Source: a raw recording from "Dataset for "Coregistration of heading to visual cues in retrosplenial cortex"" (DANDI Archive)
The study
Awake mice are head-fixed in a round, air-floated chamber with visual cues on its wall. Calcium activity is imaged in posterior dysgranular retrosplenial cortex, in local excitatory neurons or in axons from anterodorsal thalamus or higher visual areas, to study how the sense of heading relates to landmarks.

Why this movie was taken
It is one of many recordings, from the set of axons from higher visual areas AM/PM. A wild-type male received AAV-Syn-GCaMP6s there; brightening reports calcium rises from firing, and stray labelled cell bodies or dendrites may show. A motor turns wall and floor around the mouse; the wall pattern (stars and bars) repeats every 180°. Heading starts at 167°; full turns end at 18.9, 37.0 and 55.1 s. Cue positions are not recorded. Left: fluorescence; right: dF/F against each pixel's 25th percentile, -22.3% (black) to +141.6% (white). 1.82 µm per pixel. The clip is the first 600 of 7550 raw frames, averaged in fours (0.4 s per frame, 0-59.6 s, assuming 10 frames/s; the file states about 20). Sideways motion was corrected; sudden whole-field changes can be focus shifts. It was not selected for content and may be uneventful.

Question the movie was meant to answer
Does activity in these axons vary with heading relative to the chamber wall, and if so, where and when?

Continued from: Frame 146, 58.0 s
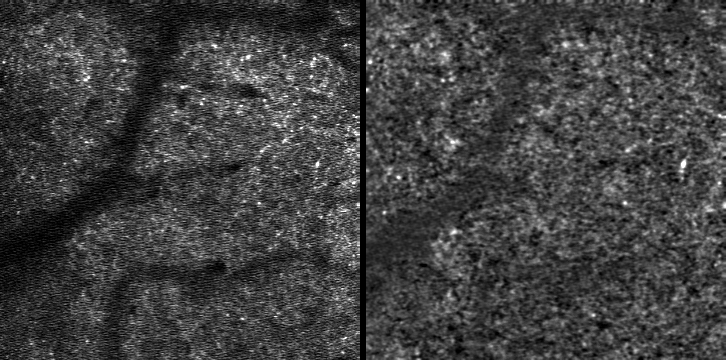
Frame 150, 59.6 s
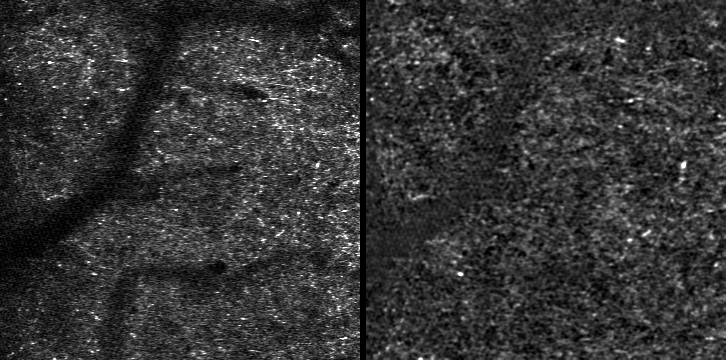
Heading-related fibres brighten again as the shared neuropil surge fades by about 12%. The beaded far fibre is rising by 59.2 s as the mouse returns toward 270°, and at 59.6 s a punctum lights up at the curved axon's bouton, near 260°, three half turns after it fired at 60-85°. The far-neuropil bouton with trailing beads stays bright, over about 150° of rotation now, and the bouton by the lower vessel's bend strengthens to its brightest, so it was never lost. A short segment toward the end of the large vessel and a beaded axon beside the small vessel also stand out from 58.8 s. Fine detail sharpens as diffuse light falls, so refocusing may help reveal them.

Across this clip, modest signals in many fibres recur every half turn at each fibre's own preferred headings, as expected for axons driven by a wall pattern that repeats every 180°. The brightest boutons mostly do something else: they stay high for many seconds or fire once. Slight brain movement locked to the rotation could contribute, but recurrence in fibres with different preferences is hard to explain by a simple back-and-forth focus shift.

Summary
Axons from visual areas AM and PM could carry landmark information into retrosplenial cortex. Spikes open calcium channels in their boutons, and GCaMP6s reports the rise, outlasting brief firing by a second or more.

Three kinds of activity overlap. First, many fibres show modest rises that recur every half turn. A beaded fibre in the far neuropil peaks near 5, 15, 24, 33, 42 and 51 s, each time close to 90° or 270°; puncta across the large vessel peak near 40° and 220°, and a far bouton near 145° and 325°. Second, the whole neuropil brightens in slow waves (0-6, 13-17, 31-36 and 55-59 s). Third, sparse bright boutons stay high for seconds: segments beside the large vessel to about 15-18 s, one across that vessel from 14 to 30 s, and a group that starts at 50.0-50.4 s.

Vessel outlines barely change, so large depth shifts are unlikely; brief blurring, as at 4.4 and 33.6 s, is real but short.

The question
Yes, activity in these axons varies with heading relative to the wall, mainly repeating every 180°. The fluorescence pattern over the field resembles itself most at whole and half turns and least in between. About 60 scattered spots follow a half-turn cycle strongly; none does so for unrelated cycle lengths between 140° and 270°. Of the 100 spots best modulated in the first half of the clip, 96 kept their preferred heading in the second half, against about 33 by chance. Preferred headings differ between neighbouring fibres, so the population passes through a sequence as the wall turns. Similarity is higher at full than at half turns, so opposite headings are not fully equivalent.

Two other recordings with this wall, one from another mouse, show the same half-turn recurrence. One recording not described as having the repeat did not, but its signal was weak. Visual drive is the simplest explanation. Brain movement locked to rotation could contribute, but one back-and-forth depth shift would revisit each plane twice per cycle, and no such mirror pattern appears. About three turns cannot define tuning widths.

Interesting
1. Half-turn recurrence suggests these axons report the visual scene more than a unique heading. Retrosplenial neurons in rats also adopt twofold directional tuning in a twofold-symmetric space, though in comparable fourfold tests many kept multidirectional firing in darkness (PMC9761682). Confidence is high for recurrence, moderate for visual drive. Compare a single-cue wall, darkness and a calcium-independent red label.

2. The slow neuropil waves do not follow heading: two came near 115°, but none at the same heading near 52 s. They may reflect arousal or movement. Confidence is moderate. Record pupil and running.

3. The brightest boutons are not the best heading reporters. Those lit at 36.4 and 50.0 s did not recur, and some fade over 10-20 s, too slowly for calcium clearing after one burst. Confidence is moderate. Trace sparsely labelled axons over many turns.

